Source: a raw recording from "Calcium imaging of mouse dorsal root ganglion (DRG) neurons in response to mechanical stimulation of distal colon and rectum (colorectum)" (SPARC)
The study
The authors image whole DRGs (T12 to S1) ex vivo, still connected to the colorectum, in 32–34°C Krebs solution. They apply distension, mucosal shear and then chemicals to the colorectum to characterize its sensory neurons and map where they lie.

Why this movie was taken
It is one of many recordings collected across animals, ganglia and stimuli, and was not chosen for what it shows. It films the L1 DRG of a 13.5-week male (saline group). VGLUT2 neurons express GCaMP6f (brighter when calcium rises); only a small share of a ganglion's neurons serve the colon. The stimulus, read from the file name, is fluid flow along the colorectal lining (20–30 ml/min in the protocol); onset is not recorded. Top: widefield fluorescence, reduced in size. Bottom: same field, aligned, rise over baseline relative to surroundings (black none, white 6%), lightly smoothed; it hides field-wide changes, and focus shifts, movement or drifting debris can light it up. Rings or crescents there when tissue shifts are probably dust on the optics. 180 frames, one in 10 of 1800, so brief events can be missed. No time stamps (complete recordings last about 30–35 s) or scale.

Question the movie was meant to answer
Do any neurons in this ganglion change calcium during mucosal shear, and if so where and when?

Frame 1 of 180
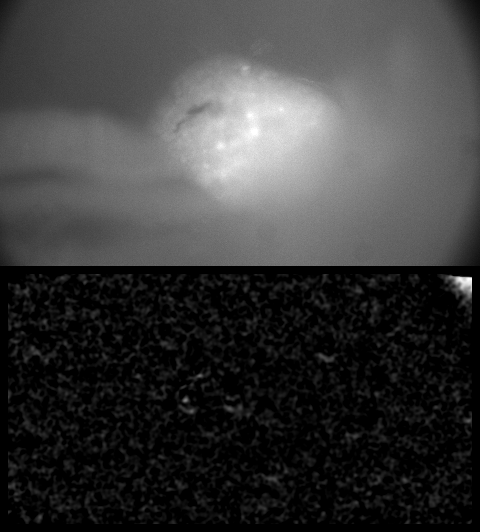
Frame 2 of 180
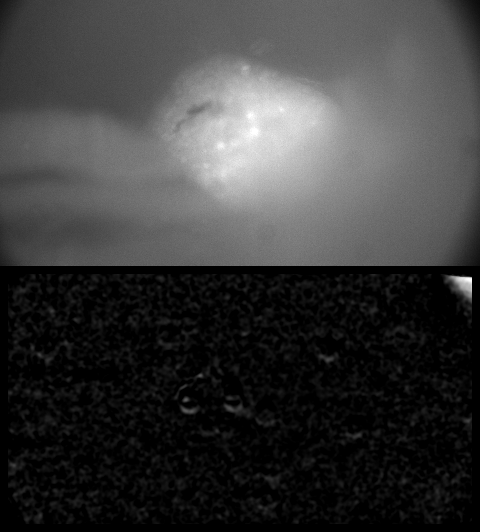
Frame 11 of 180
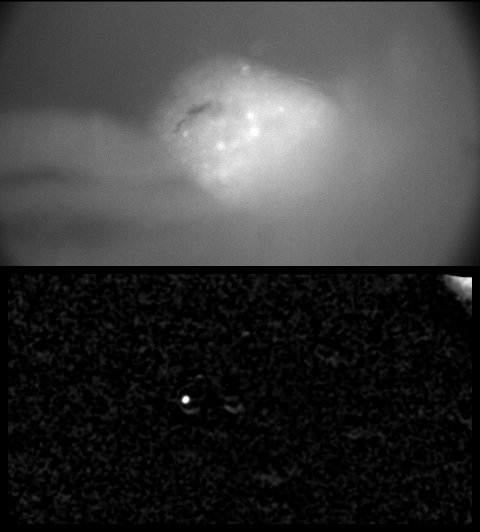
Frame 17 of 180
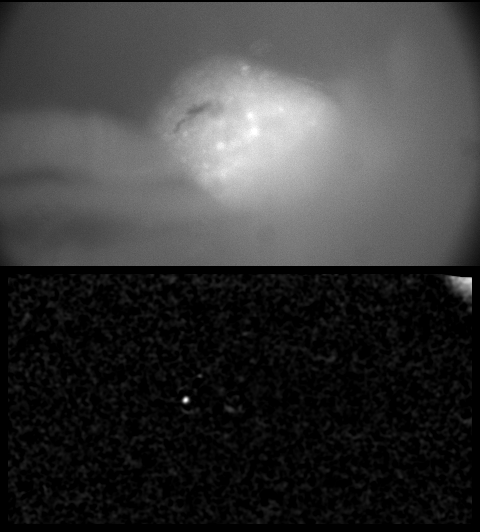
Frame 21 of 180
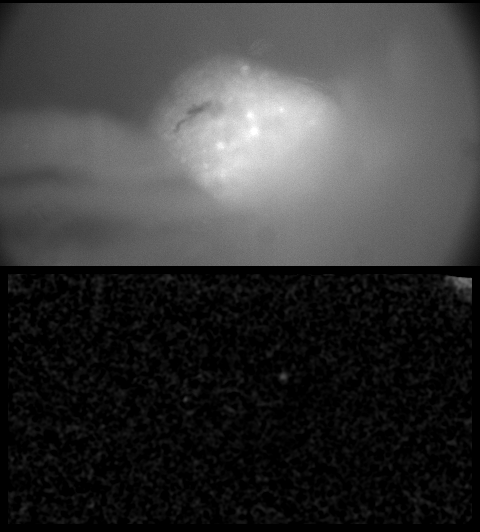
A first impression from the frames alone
One inconspicuous neuron fires in recurrent clusters through the whole recording. Seen: a compact, cell-sized rise appears at frames 7-21 (peak about 11%), 23-30, 36, 48, 86-109, 121-139, 142-153 and 167-180, with fast steps and decays of about a second at the usual rate. Neighbouring crescents do not follow it, and it returns fully to background between episodes. Established: such transients in a GCaMP6f soma report spike-driven calcium entry. Inference: it could be a colonic afferent following fluctuating shear or local contractions, an afferent of another organ, or an intrinsically bursting cell. By the earlier comparison it also fires in another shear recording and in one probable distension recording, so it is not specific to shear.

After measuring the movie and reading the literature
One nerve cell fires regardless of gut stimulation
One sensory neuron in a mouse spinal ganglion gave irregular calcium pulses that were no more frequent while the attached bowel was probably being stimulated than outside those times, so its activity in a flow recording does not show that it senses flow.

What is missing comes first: there is no valve log, flow-free baseline, pressure trace or nerve block, so stimulus timing is inferred from movement of the ganglion and the cause of firing is untested.

The first reader's neuron is real. A compact soma just below the dark streak brightens repeatedly, peaking at 11.1%. It makes 21 upward steps (18 at twice the threshold), with a fast rise and slower fall, while 0 of 197 control spots made a step above 3.5%. The trace is the same without our alignment (r 0.996) and frame-to-frame changes ignore displacement (r 0.01), so projection, averaging or registration did not create it. Keeping one frame in ten could hide or merge spikes, but cannot invent the cell. Step sizes fit single-spike transients in this preparation; that each is one spike is inferred.

'Recurrent clusters' says too much. The intervals do not differ from random placement (p 0.24; longest gap p 0.10), though close events are merged and the test is weak; one setting in one other movie gave p 0.03. Irregular low-rate firing with long pauses is the safe wording.

Timing is the useful addition. In the main movie tissue shifts at frames 11-22 and returns at 140-147. The cell fires before and after. Over the three recordings in which it is active, 28 of 45 events fall inside inferred stimulus windows against 30.6 expected. In the distension run lyr2_2 its mean rise falls over the four steps. In lyr1_1 it is silent, although focus matches an active run and 99 of 100 injected 3% transients were recovered.

The last result also counts against simple steady ongoing activity: something turned the cell on. In lyr2_2 and lyr1_2 most firing is early, so a response to an unlogged early event, or flow preceding movement, is not excluded. A colonic ending, another organ and a cut axon all remain possible sources.

The record and the passages read of the method paper do not mention such cells. The nearest known result is in vivo: 10.2% of DRG neurons in control mice classed spontaneously active. What is left is one more example, in one cell of one animal; two other animals showed none among their strongest spots.

The practical point is narrow. The paper calls a cell that responds to shear but not distension 'mucosal'. If this cell's firing were scored as a response, lyr1_1 with lyr1_2 could give it that label, and lyr2_2 would contradict it. Whether the authors counted it is unknown. Full-rate traces with valve times and a flow-free baseline would settle it.

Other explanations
1. Motion, focus, dust or processing artefact: <2%. Against: same trace unaligned (r 0.996), 0 of 197 controls with a step >3.5%, kinetics, place.
2. Mucosal (shear) afferent: about 10%. For: active in 2 of 2 shear movies. Against: 19 of 30 shear-movie events inside windows versus 20.8 expected; also active in a distension movie. Flow could begin before the ganglion moves.
3. Graded distension afferent: <3%. Silent in lyr1_1; falls with step number in lyr2_2.
4. Colonic afferent driven by spontaneous contractions or slow after-effects of earlier stimuli: about 15%. Fits silence in lyr1_1 then later activity, if file numbers give recording order (inferred). Untestable here.
5. Ending in another organ, or a cut axon's injury discharge: a possible cause of the best explanation, not separable from it.
6. Vessel-motion clustered firing: about 1%; needs groups of cells and nerve injury.

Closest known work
Nearest: PMC11017743 (opened, passages): in vivo L4 DRG GCaMP6s; 10.2% of neurons in control mice (n=3) and 7.9% in a saline group classed spontaneously active. Same: calcium transients without applied stimulus in DRG of control mice. Differs: in vivo, somatic ganglion, lidocaine test. Left as new: only one further example, in an ex vivo L1 ganglion with colorectum attached, and its lack of lock to inferred stimulation.
PMC6513768 (opened, passages): same group and method, L5-S1, transients >3% per spike; returned passages report evoked responses only.
PMC7991386 (opened): same preparation, T12-S1; evoked only in passages read.
PMC12140901 (opened, passages): groups of neighbouring neurons after nerve injury, never in sham.
PMC6971316 (opened, passages): ongoing discharge of mouse lumbar splanchnic nerve ex vivo, subtracted as baseline; multiunit.
PMC3791392 (opened, passages): ongoing transients in afferent endings of stretched mouse colon; endings, L6-S2.

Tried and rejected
Simultaneous two-plane recording: lyr1_2 and lyr2_2 cell traces correlate 0.54, but tissue movements differ, so separate runs. Entrainment to the ~4-frame tissue oscillation of lyr1_2: no matching spectral peak over frames 25-115. Clustering beyond random: not shown. Shear locking: not shown. lyr1_1 silence as defocus or insensitivity: rejected by focal match, position scan (max 1.7%) and injected transients. Fixed-pattern registration failed in the main movie after frame 140; border width used instead.

